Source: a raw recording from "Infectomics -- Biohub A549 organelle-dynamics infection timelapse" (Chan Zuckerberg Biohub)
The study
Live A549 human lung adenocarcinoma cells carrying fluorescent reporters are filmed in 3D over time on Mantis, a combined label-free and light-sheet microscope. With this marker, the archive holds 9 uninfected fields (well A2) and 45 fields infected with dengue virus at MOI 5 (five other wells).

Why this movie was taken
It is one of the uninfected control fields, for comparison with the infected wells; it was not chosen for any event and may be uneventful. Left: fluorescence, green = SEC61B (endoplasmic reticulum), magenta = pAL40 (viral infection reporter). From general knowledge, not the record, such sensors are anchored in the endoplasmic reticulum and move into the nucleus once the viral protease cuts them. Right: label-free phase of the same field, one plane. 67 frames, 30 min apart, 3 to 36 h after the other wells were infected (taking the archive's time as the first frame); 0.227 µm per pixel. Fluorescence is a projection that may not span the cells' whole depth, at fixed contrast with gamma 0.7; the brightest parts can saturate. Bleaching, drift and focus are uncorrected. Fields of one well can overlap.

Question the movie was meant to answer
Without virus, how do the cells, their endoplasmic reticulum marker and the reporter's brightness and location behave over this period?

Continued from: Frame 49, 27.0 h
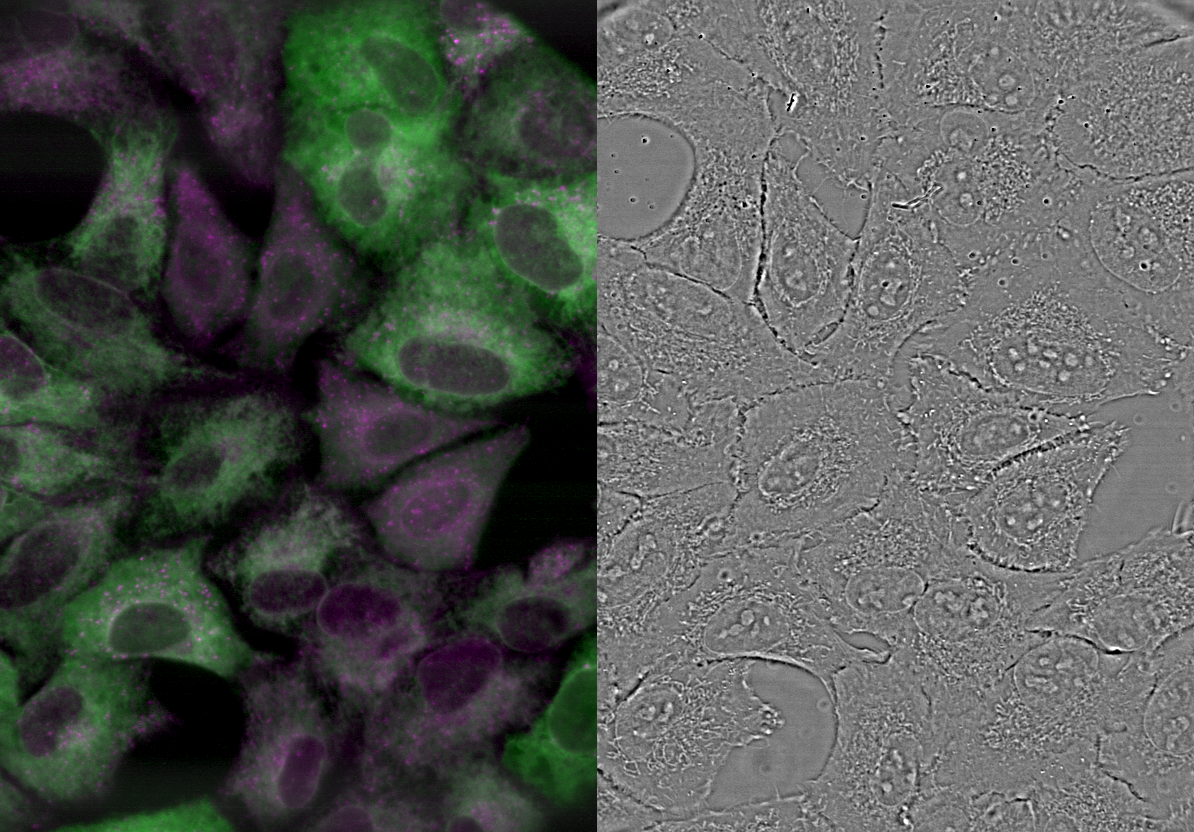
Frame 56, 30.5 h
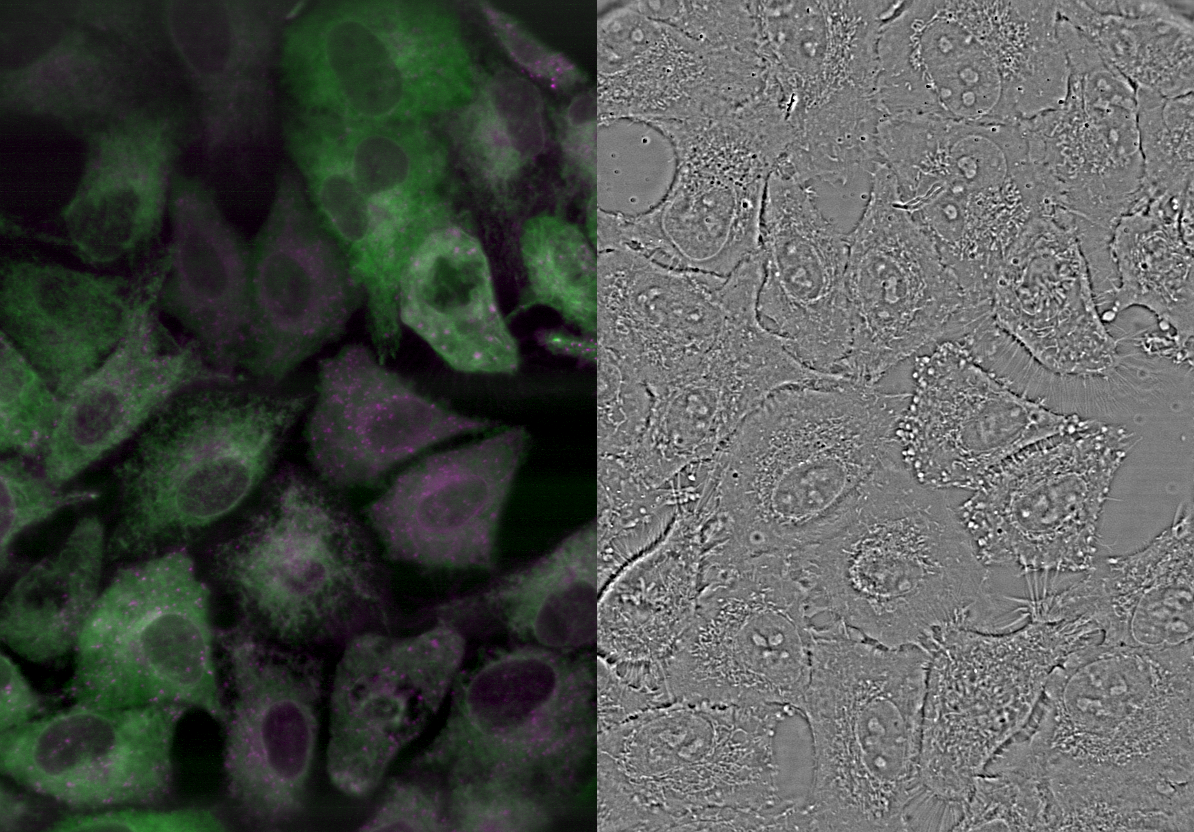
The uninfected sheet keeps dividing as it crawls, ending in a burst of cell contraction that probably includes several mitotic entries. In the upper corner, a cell draws in around a SEC61B-poor zone at 27.5 h, and by 28.0 h two nucleated cells lie there, so it has divided. The SEC61B-rich cell above the compact cell's daughters keeps reshaping and turning its nucleus until 30.0 h, when internal contours appear. By 30.5 h it is compact and trails retraction fibres, with dense ER around an irregular SEC61B-poor centre, as in earlier mitoses. A SEC61B-rich cell at the field's edge contracts around a similar dark zone by 30.0 h, probably in mitosis, and a cell on the opposite side contracts by 30.5 h.

The central cell loses its sharp nucleus, whose pAL40 had stayed below half the cytoplasmic level; nuclear envelope breakdown is likely, but its patchy interior leaves stress or death possible.

The lower sister stays flat with its two nuclear lobes. The compact cell's daughters develop beaded, probably blebbing margins yet keep intact nuclei and diffuse pAL40. The lower gap narrows to a slit as cells spread. Dimmer signal in the upper cells at 30.5 h may reflect focus, so it does not show reporter loss.

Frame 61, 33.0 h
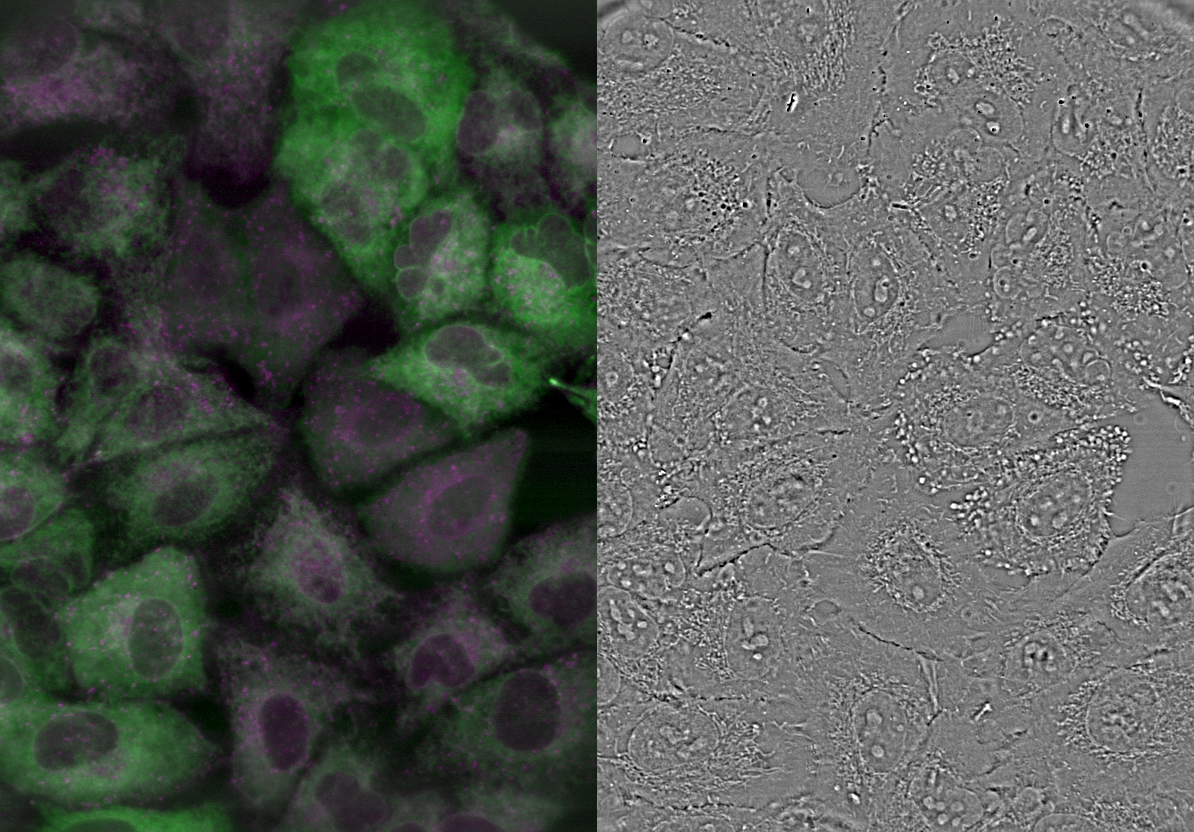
The contractions at 30.5 h were largely mitotic, and the divisions are completed without virus. The SEC61B-rich cell above the compact cell's daughters is two cells with ER-rimmed nuclei by 31.0 h. Both nuclei are lobed; the upper keeps several lobes through 33.0 h, as might follow imperfect envelope re-formation. The SEC61B-rich cell at the field's edge also has a re-formed, ER-rimmed nucleus by 31.0 h with part of a second beside it, so it probably divided. The central cell divided rather than died: it is sharply contracted amid retraction fibres at 31.0 h, but two nucleated cells spread by 31.5 h. One again has a SEC61B-poor nucleus with pAL40 at about 0.4 times the cytoplasm, like its mother's, so division did not load the nucleus with reporter.

At the opposite edge, one contracted cell gives way to neighbouring nuclei by 31.5 h, and another contracts into irregular bodies at 32.0 h that respread by 33.0 h; both probably divided. Cells meanwhile close the round upper gap and lower slit. The top nucleus and the lower sister's become more lobed in spread cells. Upper-cell signal recovers by 31.0 h, favouring focus over reporter loss.

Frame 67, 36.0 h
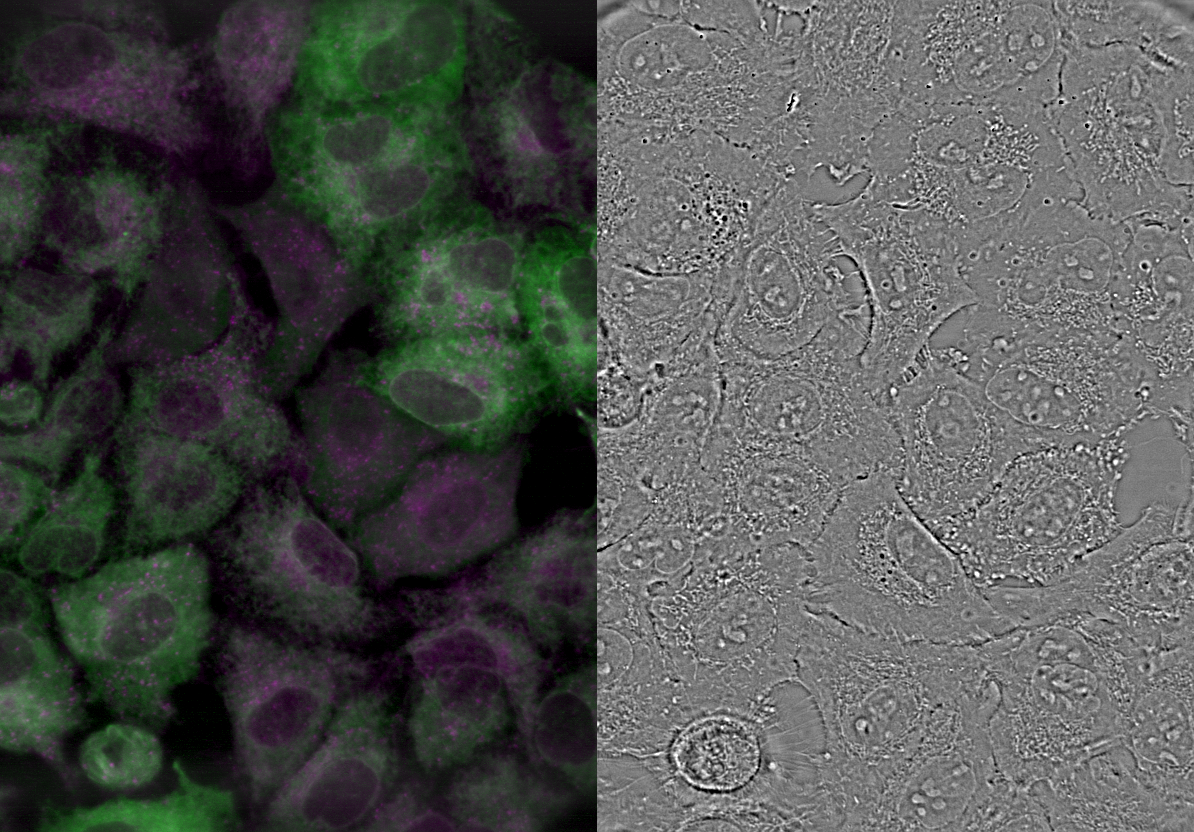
Division, crawling and nuclear remodelling continue without virus to the end. A cell at the sheet's lower edge, flat at 33.5 h, contracts around a SEC61B-poor centre at 34.0 h. Two nucleated cells spread there by 34.5 h, so it probably divided. Other cells round at the field margins by 35.5 h, and the SEC61B-rich cell below becomes a sphere on retraction fibres at 36.0 h. Mitosis is likely, but its fate is unseen.

The newer SEC61B-rich sisters' nuclei lose most of their lobes. The lower nucleus splits into lobes again, then is a smooth oval at 36.0 h; the upper keeps a small separate-looking lobe or micronucleus. Permanent envelope defects now seem less likely than reversible deformation. The flat cell's daughters pull apart, leaving retraction fibres, and the upper compact-cell daughter loses its beaded margin.

Both markers end dim: since 3 h the typical level in cells has fallen about 45% for SEC61B and 40% for pAL40, and bright pAL40 puncta have shrunk from about 5% of the cell area to 0.3%. The remaining pAL40 still rims nuclei and follows the ER, and nuclei stay dimmer than the surrounding cytoplasm, so no nuclear accumulation has developed.

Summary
In these uninfected A549 cells, a continuous ER marked by SEC61B surrounds the nucleus and thins into a peripheral network, reorganizing as cells crawl and divide. A loose island covering about 40% of the field at 3 h becomes a nearly closed sheet by 36 h through migration, immigration and division. A left-edge cell divided at 7.5–8.5 h, the central cell at 9–10 h, the SEC61B-rich cell beside the compact cell at 10.5–12 h, the compact cell at 14.5–15.5 h and the flat, SEC61B-poor cell at 16–17 h. Further divisions followed, including one at 27.5–28 h and a burst near 30–31.5 h. Mitotic cells rounded on retraction fibres with ER around a SEC61B-poor centre, and followed daughters rebuilt ER-rimmed nuclei and respread. From about 17.5 h crawling cells closed the large gap, while SEC61B-rich nuclei indented and recovered. pAL40 kept two parts, bright puncta and a fainter ER and nuclear-rim network. No death was confirmed, and a sphere at 36 h, probably mitotic, is unresolved.

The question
Largely answered for this well. Without virus, the cells stay healthy, motile and proliferative, and the ER keeps its perinuclear density and lacy edge outside mitosis. SEC61B level varies widely between cells. pAL40 stays on the ER: away from puncta it follows SEC61B's fine pattern throughout (correlation 0.45–0.57), and at metaphase it avoids the chromosome zone (20 h). Nuclei remain dimmer than the cytoplasm, with median ratios of 0.60–0.77 from 3 to 36 h; only 2 of 81 nuclear measurements reached just above 1, and none did in two other fields of the well. Magenta-looking nuclei mostly lack SEC61B rather than gain reporter. In two infected fields the same ratio starts at 0.5–0.7, approaches or passes 1 by 7.5–10.5 h and is about 8 or more after 17.5 h, far outside this baseline; a similar ER-anchored reporter moves into nuclei from about 8 h (PMC9640912). Both signals fall steadily from the start: by 36 h typical SEC61B is down about 45%, pAL40 about 40%, and bright puncta from about 5% to 0.3% of the cell area. The other two control fields dim too. Bleaching, dilution by division, spreading, focus or real loss cannot be separated. All three control fields come from one well and may overlap, so well-to-well variation is untested.

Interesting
1. SEC61B-rich nuclei become lobed in spread interphase cells and often recover (17.5, 22.5–27, 33–36 h), with ER and pAL40 clusters at clefts. Forces around the centrosome on a soft envelope could cause this. The deformation is clear; the cause, including SEC61B overexpression, is uncertain. Label lamin, centrosome and microtubules, perturb microtubules or myosin, and compare SEC61B levels.

2. The compact cell's smooth, SEC61B-poor pAL40 passes to both daughters (15–17.5 h), and its total stays roughly constant at 3–14 h while brightness changes inversely with spread area. A high reporter-to-SEC61B ratio, inherited at division, fits this; rimmed, dimmer nuclei argue against free, cleaved reporter. Inheritance is fairly secure, and membrane anchoring likely but not proven. Sort these cells, blot for reporter fragments, fractionate membranes, and image an uncleavable version.

3. pAL40 puncta gather into fewer, larger clusters in some mitoses (11–12.5 h), pass to daughters, and fade faster than the ER-like signal. They may be lysosomes, since some red fluorescent proteins persist there and can be cut from their fusion partners (PMC3931630), or endosomes or aggregates; confidence is low, and pAL40's fluorophore is not stated. Test colocalization with LAMP1 and LysoTracker, microtubule dependence, and fading at lower light dose.

